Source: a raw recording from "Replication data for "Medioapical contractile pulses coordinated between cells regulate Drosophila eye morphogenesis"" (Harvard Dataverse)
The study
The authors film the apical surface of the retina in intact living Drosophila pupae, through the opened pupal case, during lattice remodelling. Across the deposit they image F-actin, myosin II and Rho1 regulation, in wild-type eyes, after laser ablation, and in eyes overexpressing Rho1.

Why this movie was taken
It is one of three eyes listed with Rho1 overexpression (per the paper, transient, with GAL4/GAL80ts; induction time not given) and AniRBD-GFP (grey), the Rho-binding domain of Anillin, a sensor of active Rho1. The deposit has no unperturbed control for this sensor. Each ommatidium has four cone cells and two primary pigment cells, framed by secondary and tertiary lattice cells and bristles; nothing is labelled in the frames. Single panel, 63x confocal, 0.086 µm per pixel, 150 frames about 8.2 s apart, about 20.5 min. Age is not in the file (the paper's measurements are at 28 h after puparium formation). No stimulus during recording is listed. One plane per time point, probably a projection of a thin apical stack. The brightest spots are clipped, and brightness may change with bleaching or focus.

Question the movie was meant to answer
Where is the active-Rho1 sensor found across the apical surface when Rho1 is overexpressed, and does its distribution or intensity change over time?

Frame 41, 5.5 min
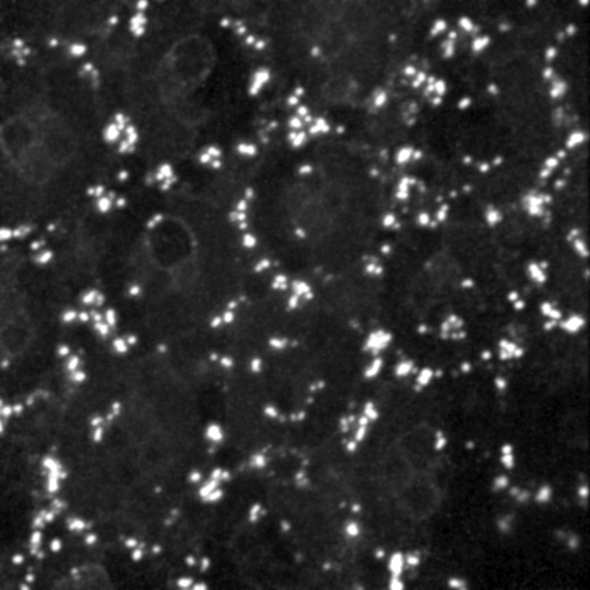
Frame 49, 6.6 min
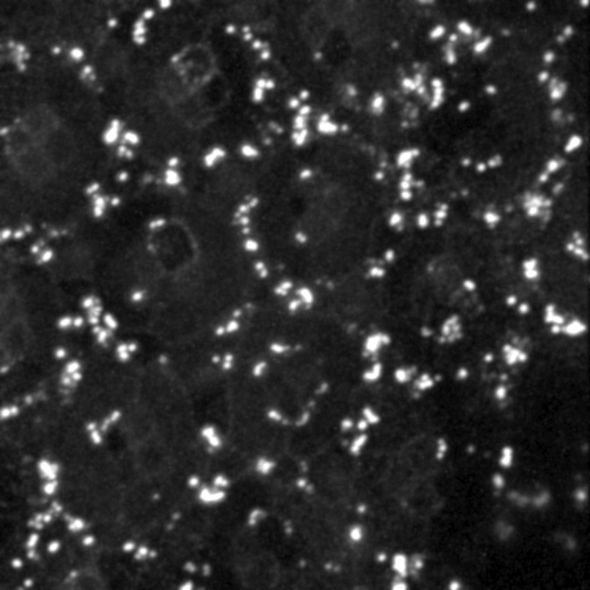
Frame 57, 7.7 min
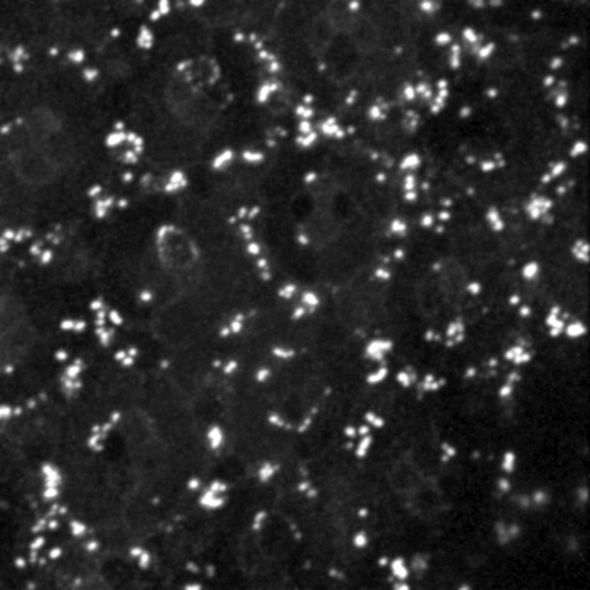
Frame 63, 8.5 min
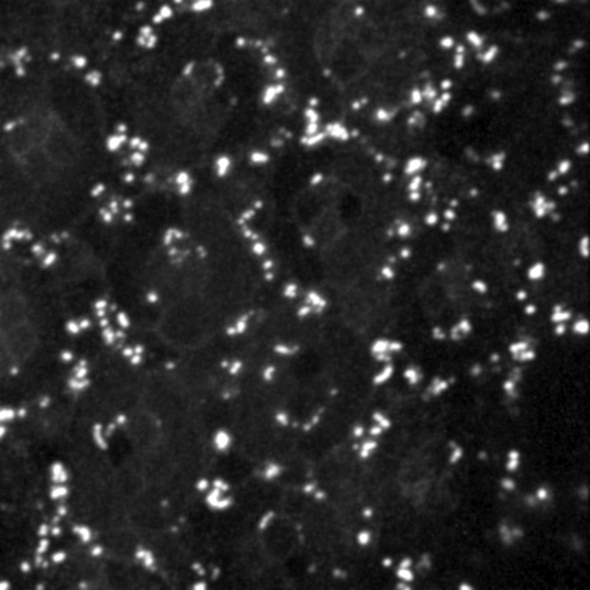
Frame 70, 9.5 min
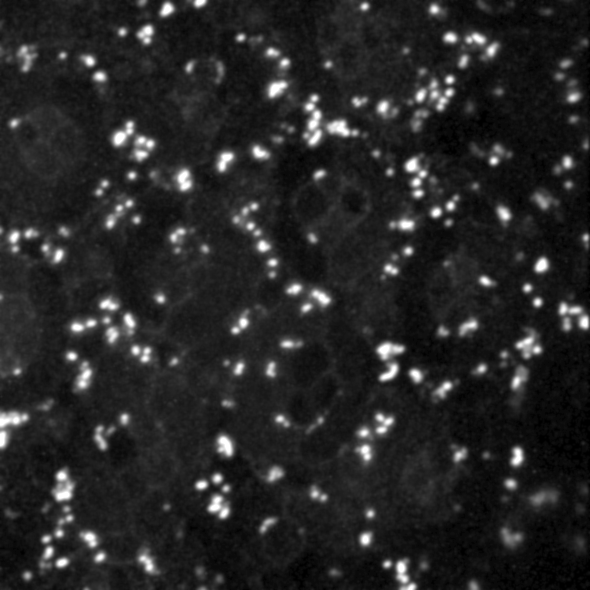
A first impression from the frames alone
One cone-cell contour gains active-Rho1 sensor, turns granular, closes in and breaks into foci. Seen: the smooth ring, about 4.2 µm wide at 5.5 min, gains sensor. It beads first on the side facing the flanking primary cell (6.6-7.0 min), narrows from about 4.0 to 2.4 µm by 8.3 min as granules fill its interior, and opens into an upper arc plus a few spots. The field does not brighten. Established: Rho1-GTP activates Rho kinase and myosin II. Inference: a cell-autonomous pulse of cortical Rho1 drives apical contraction. The early rim gain at near-constant width suggests that activation precedes shortening.

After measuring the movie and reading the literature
Eye cone cells light up as they shrink
In fly eyes making extra Rho1, seven hand-picked cells, probably lens-forming cone cells, gained a bright rim and granules of active-Rho1 sensor while their apparent top area shrank by 38-70%; what drives this, and whether normal eyes do it, is untested.

Tests that would settle cause could not be run: there is no membrane marker, z-stack, myosin channel, Rho kinase inhibition or eye without Rho1 overexpression for this sensor.

The event itself is real. In the ommatidium left of centre, one cell inside the primary-cell pair has a dark apex outlined by a faint smooth ring. For over two minutes the outline stays near 14 um2 while its rim doubles in sensor and total signal rises from 24 to 80 units (frames 33-49). It then beads, fills with granules, shrinks to 6 um2 by frame 61 and breaks into an arc and foci. The field dims meanwhile, so gain or refocusing is not the cause. A random-disc comparison is supportive but modest: 2-4% of discs gain as much.

Seven events picked by eye, three in this eye and two in each other Rho1-overexpressing eye, share the course from ring to granules to foci. Their outlines shrink by 38-70%, and sensor rises in all seven even in a disc that does not shrink, so concentration within a smaller outline is not enough. Two of the seven may be the same cell. The target reopens as a dark disc later; that return was measured once.

Several results narrow the claim. Total sensor leads shrinkage in six of seven events (median 33 s), but rim signal leads by only one frame on median and lags in two. In one cell the area falls first. Two events lack a clean plateau. An unselected search for closing dark discs found 117, of which 25 brightened; it is too crude for a rate, since it misses most known events, but some closures clearly brighten little. The claim is thus about some cells, not all cone cells. Cell autonomy is not shown: an adjacent pair contracts together.

One plane per time point, probably a thin projection, could create part of the shrinkage if a domed or cratered apex moves through it, and signal could enter from below. Rising signal at constant area and lasting foci make this unlikely as the whole story. Whether Rho1 drives closure or follows tension is open; cone-cell identity is inferred from position.

The source paper could not be opened; the record mentions lattice-cell work and sensor aggregates. The nearest opened paper, PMC8180261, shows pulsatile apical myosin in normal cone cells and their relaxation without RhoA. What is left as new is the rim-to-granule-to-foci course of the Rho1 sensor during shrinkage, seen so far only with excess Rho1.

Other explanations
1) Projection or slice effect: a domed or cratered apex moves through a thin stack shown as one plane. For: the disc is darker than background; focus drifts. Against: signal rises at constant apparent area in the target, rim puncta move inward, foci persist. Could produce part of the shrinkage, and an influx from outside the slice could produce part of the sensor gain. About 0.2 as main cause.
2) Whole-field focus, bleaching or gain: field dims during the target event. Below 0.03.
3) Passive concentration of cortex-bound sensor: rim signal rises fastest during shrinkage, but total in a fixed disc rises in 7 of 7. Contributes; about 0.1 alone.
4) Sensor aggregation unrelated to contraction: fits the final foci (the record reports aggregates), not the smooth rim. About 0.1.
5) Squeezing by neighbours, with Rho1 following tension: not excluded; the Eye 3 lower cell fits it. About 0.2.
6) Selection: seven events chosen because they were visible; closures without much brightening exist. This limits the claim to 'some cells', not the reality of the events.

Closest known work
Nearest, PMC8180261 (passages opened): normal cone cells show pulsatile apical-medial myosin II, and RhoA loss relaxes them. Same: cell type, pulsing, RhoA need. Left as new: an active-Rho1 sensor going from rim to granules to foci as the outline shrinks, under Rho1 overexpression.
PMC5443664 (passages opened): an active-Rho1 biosensor showed no significant variation among ommatidial contacts (data not shown). Differs: no overexpression, not minute-scale.
PMC10659369 (passages opened): raised RhoGEF2 plus a RhoGAP makes embryo cortex wave, RhoA leading myosin by about 3.6 s. Differs: tissue, waves.
PMC3174941 (abstract only): DRhoGEF2 overexpression lengthens amnioserosa contractions. Differs: tissue, no sensor.
PMC9000090 (abstract only): model of RhoA-driven pulsatile contraction.

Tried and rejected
Field brightening or splice in the target window: rejected. Contours after frame 61 in a check: not used. Lead times in a check came from trailing averages and thresholds (up to 131 s for the target, negative for Eye 3's lower cell): replaced by averages centred in time, tracked forward and backward. Three-frame averaging still limits timing to about one frame. Dark-disc threshold fails near frames 17-27 and after about 130. Unselected closure search: run as a check on selection; 25 of 117 brightened, but it misses or truncates most known events, so no rate is claimed. A check returned nothing and was rerun as 39 and 40. No period is claimed: no cell gives two certain cycles; the two Eye 2 contractions are about 17 min apart.

